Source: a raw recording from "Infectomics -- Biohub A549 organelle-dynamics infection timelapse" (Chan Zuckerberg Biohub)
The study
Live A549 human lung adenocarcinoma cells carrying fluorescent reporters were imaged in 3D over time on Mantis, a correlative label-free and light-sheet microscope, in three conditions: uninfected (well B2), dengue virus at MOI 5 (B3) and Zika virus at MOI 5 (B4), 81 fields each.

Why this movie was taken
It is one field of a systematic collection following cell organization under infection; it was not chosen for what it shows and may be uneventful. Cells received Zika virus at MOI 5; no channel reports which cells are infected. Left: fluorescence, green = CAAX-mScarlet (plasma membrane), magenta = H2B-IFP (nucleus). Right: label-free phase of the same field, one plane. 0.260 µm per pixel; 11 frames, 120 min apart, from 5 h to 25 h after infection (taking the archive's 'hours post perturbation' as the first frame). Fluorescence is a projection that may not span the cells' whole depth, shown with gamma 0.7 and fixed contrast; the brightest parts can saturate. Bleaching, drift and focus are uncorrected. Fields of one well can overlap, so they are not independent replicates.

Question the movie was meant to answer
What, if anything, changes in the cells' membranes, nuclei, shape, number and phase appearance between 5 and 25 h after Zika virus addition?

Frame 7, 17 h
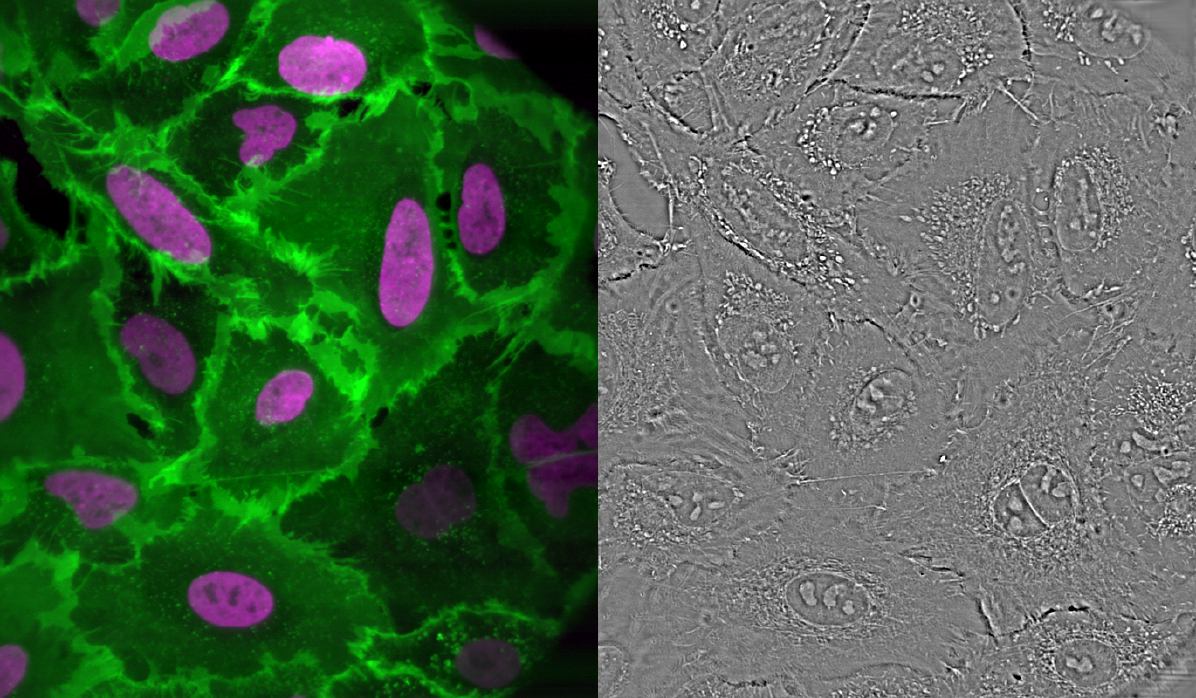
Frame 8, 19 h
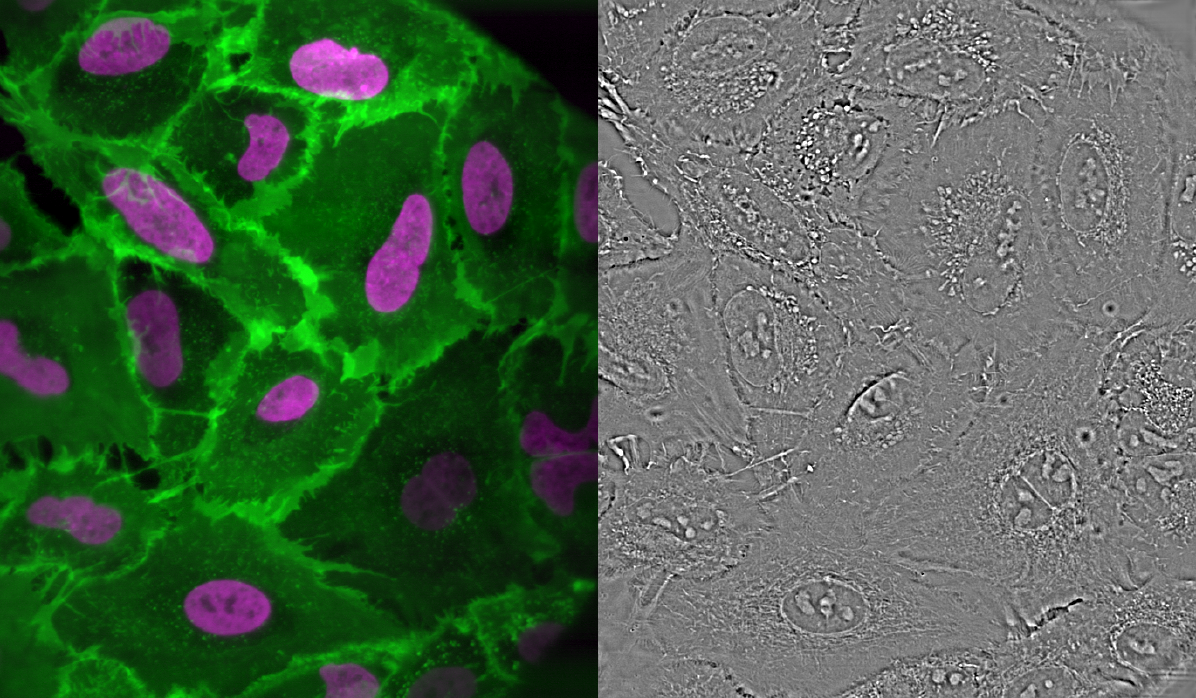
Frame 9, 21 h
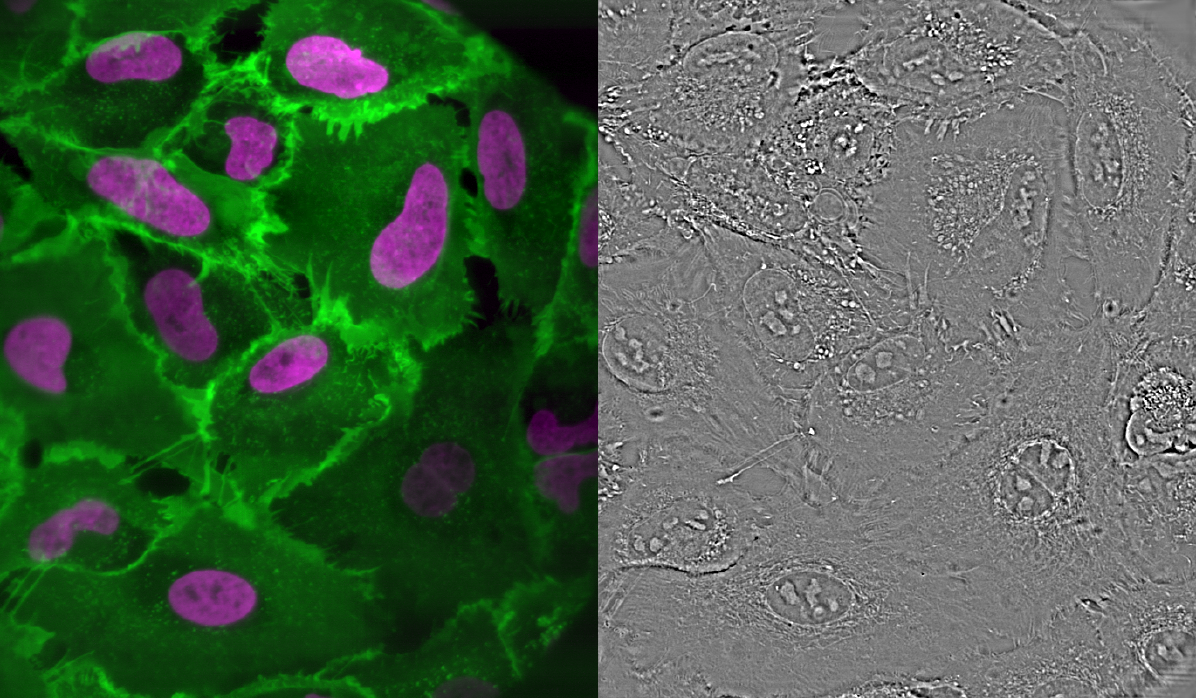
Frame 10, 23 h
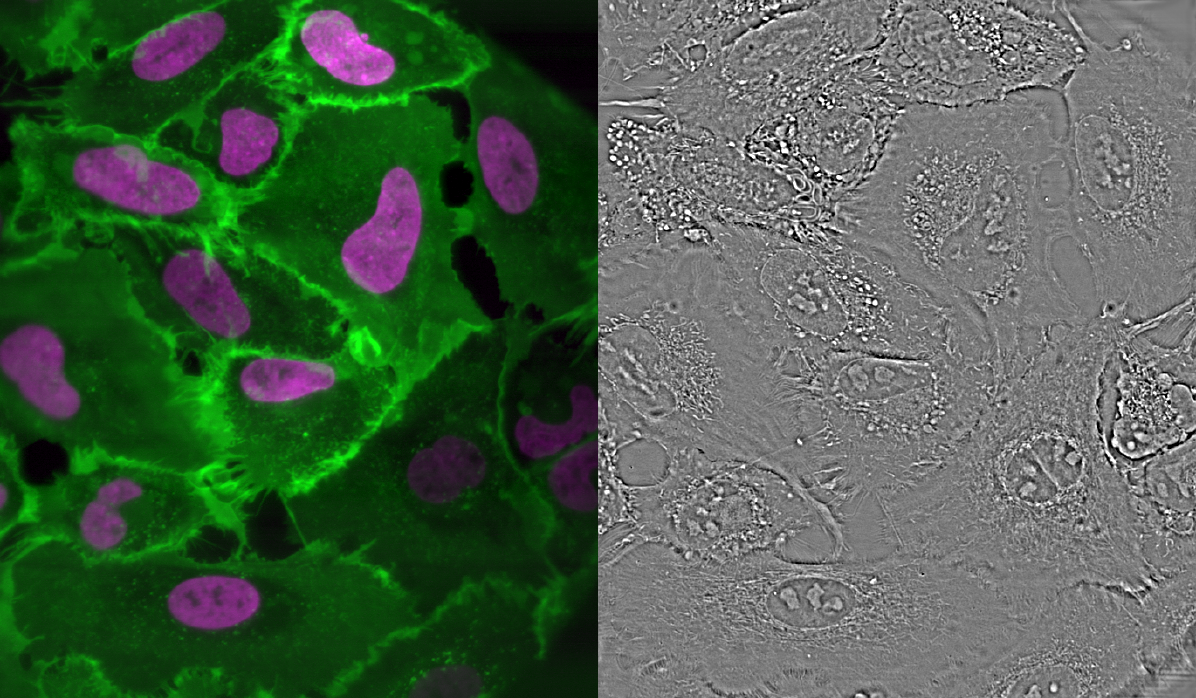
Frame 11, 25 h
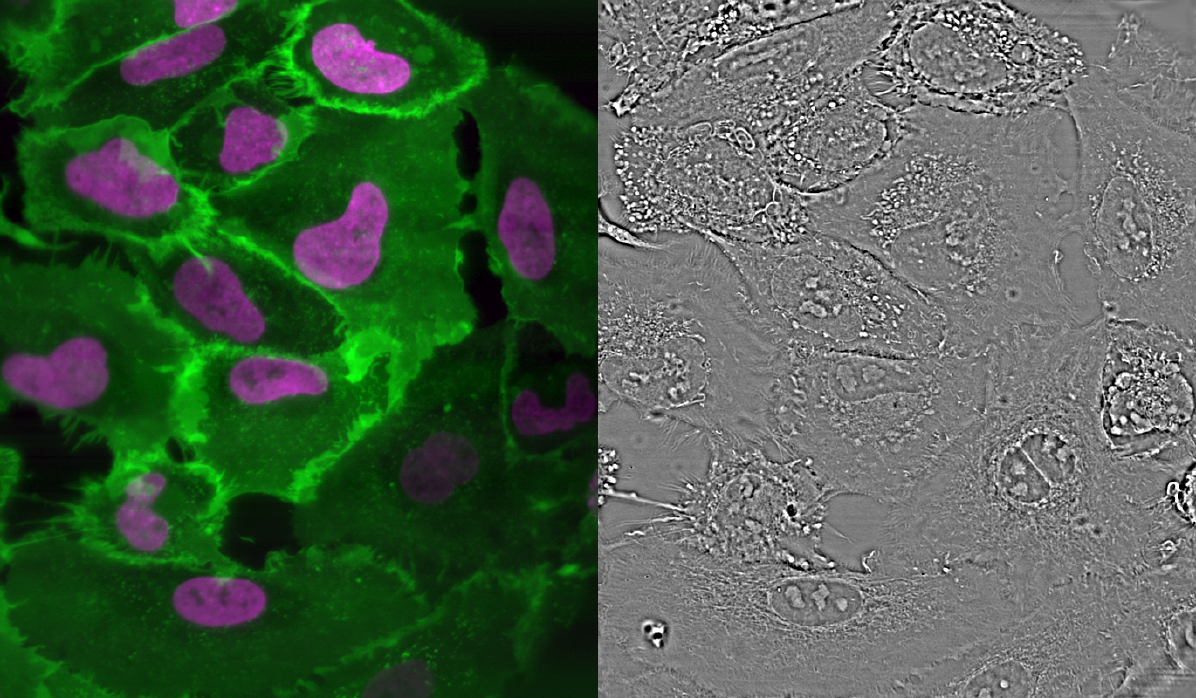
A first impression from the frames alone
A smooth nucleus progressively folds around a one-sided granule mass, while border holes open on its other side. The nucleus is a smooth ellipse at 17 h, waisted at 19 h and increasingly concave from 21 to 25 h, always toward the phase granules. The chromatin stays evenly textured and no CAAX patch lies over the dent, so a neighbour pressing from above is a poor explanation. The granules were already on that side at 17 h, before the dent, so the organelle mass may bend the nucleus. In other work Zika gathers ER membranes beside the nucleus and can dent it. A centrosome-Golgi pole, or tension from the failing border, could do the same.

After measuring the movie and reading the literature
Cell nucleus bends around neighbouring organelle cluster
In two cells, one in each of the two Zika-exposed fields examined, an oval nucleus bent into a kidney shape facing a one-sided cluster of granules, but uninfected cells also have dented nuclei and neither the cause nor a role for the virus was tested.

A cell's nucleus is soft enough to be shaped by what lies beside it. In this Zika-exposed field one spread cell shows its nucleus changing from a smooth oval (dent 0.3-0.6 µm, 5-17 h) to a kidney shape: 1.4, 2.4, 2.9 and 4.0 µm at 19, 21, 23 and 25 h. The separate phase plane shows the same outline, chromatin texture is unchanged and no membrane patch covers the dent. The first reader's description holds. A projection could still exaggerate a tilted bend; the 3D stack was not available.

The dent faces a granule mass, which lay below the nucleus at 11-13 h and on its left by 17 h, before the dent. Granular area was 3 to 19 times greater on the dent side, although a coarser score gives less contrast and the mass lies 41-61 degrees off the dent's direction. Border holes opposite were 9 µm2 at 17 h and became large (about 129 µm2) at 21 h, after the dent had begun, so their opening is a weak candidate cause.

How general is it? I saw progressive folding in two cells, one in each of two Zika movies. I did not track for it in controls. The population test went against a general link: in Zika movies deep dents faced granules in 66% of 58 nucleus-frames, and undented nuclei scored 69% of 67. One uninfected movie showed a strong bias (88% of 25); the other two did not.

Is it viral? At 21-25 h, 45-48% of Zika nucleus-frames were dented, against 9-20% uninfected and 15% dengue. But by a second segmentation Zika was 10/22 at 5 h and 11/24 at 25 h, no rise, while uninfected went from 11/35 to 12/49. Control fields also became more crowded. With one well per condition and no infection marker, the gap may reflect density or spreading.

My explanation (inference) is that the organelle and cytoskeletal pole bends the nucleus, infected or not. A viral ER compartment could be that pole: perinuclear ER compartments and perinuclear gathering of cytoskeleton at 24 h are published. Nothing here tests it.

No paper comes with the record. The nearest opened result is vimentin at nuclear concavities, with vimentin needed for dysmorphia in A549. What remains new is the live order of events in one measured cell and one seen cell. Staining the same cells for viral protein, vimentin and centrosome, with blind tracking in all three wells at matched density, would decide.

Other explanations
1) Zika replication compartment (compacted ER) as the pole: about 0.15-0.2, a special case of the best explanation. For: dented fraction at 21-25 h (>1.3 µm) 0.48 and 0.45 in two Zika movies vs 0.09, 0.11, 0.20 uninfected and 0.15 dengue; perinuclear ZIKV ER compartments are published. Against: no infection marker and one well per condition. The contrast owes much to controls falling (0.32 to 0.14) while Zika rose 0.33 to 0.47. With the second segmentation Zika did not rise at all: 10/22 at 5 h, 11/24 at 25 h, while uninfected went 11/35 to 12/49 and dengue 2/12 to 4/20. Control fields gained nuclei (35 to 49 scored objects) and Zika hardly did (22 to 24), so cell density or spreading is a confounder. Discarding evident nuclear pairs and segmentation errors from the 25 h gallery, unblinded, leaves 10/23 Zika, 6/43 uninfected, 3/19 dengue, so errors do not create the late gap, but they do not show a time change either.
2) Spreading or density of the cell and border tension: about 0.2. For: large holes open in the same frames. Against: dent starts at 19 h, before large holes; the oval nucleus across the holes stays undented; the second bent cell shows no matching hole in its crop. Not tested across cells.
3) Neighbour pressing from above: about 0.03. No CAAX overlay at the dent.
4) Tilt, projection, focus or segmentation: about 0.07. The projection could turn a tilt or out-of-plane lobe of an already bent nucleus into an apparent dent, and the one-plane phase could miss granules elsewhere in depth. Against: two segmentations and the independent phase plane show the concavity, over four intervals. No temporal averaging was applied that I know of; 2 h sampling hides back-and-forth changes.

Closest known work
Nearest: PMC11647624 (opened, passages): vimentin filaments accumulate at the concavity of dysmorphic nuclei in MDA-MB-231; vimentin knockout largely prevents TGFbeta-induced nuclear dysmorphia in A549. Same: material at a nuclear concavity, A549. Differs: stained cells in the passages read, no virus, no phase granules, no single nucleus followed. What is left as new: only the live order, granules first and fold after, in one measured cell plus one seen cell.
PMC10766649 (opened, passages): at 24 h of ZIKV infection F-actin, tubulin and vimentin move perinuclear, SUN2-dependent. Differs: no nuclear bending in the passages read.
PMC10754076 (opened): flaviviruses gather ER in perinuclear compartments of 50-300 µm2. No match for indent/concave/kidney/deform.
PMC7708840 (opened, passages): crescent-shaped dense perinuclear ER with dsRNA in ZIKV-infected cells (U87). No nuclear bending in passages read.
PMC8699624 (opened; abstract): toroidal ZIKV viroplasm and microtubules; no match for nuclear-shape terms.
PMC13517270 (opened; abstract): ZIKV compartments adjacent to the nucleus, NS3-driven; no match for nuclear-shape terms.
Not opened: PMC5507932, PMC10076026 (cytoskeletal control of nuclear shape, abstracts).

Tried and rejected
First scoring runs failed on a library attribute. The strict CAAX filter left 5, 2 and 16 dented nucleus-frames in the controls and 1 in dengue; dent/opposite log2 was +0.40, -1.44, +0.73 and -0.15, i.e. inconsistent. Its late dented fractions were 0.57 and 0.44 (Zika), 0.12, 0.25, 0.21 (uninfected), 0.12 (dengue). Replaced by a local-normal score. Centroid-based granule angle includes cell-border texture and is noisy early, so placement before 17 h rests on viewing. The hole detector also picked up a dim cytoplasmic patch at 19 h and missed the small holes, so no 19 h hole area is given (corrected from my first draft, as is the 21 h area). Automatic counts include binucleate pairs and jagged dim nuclei. Frame 1 H2B partly saturated, not used. Blind scoring and control tracking were not done.

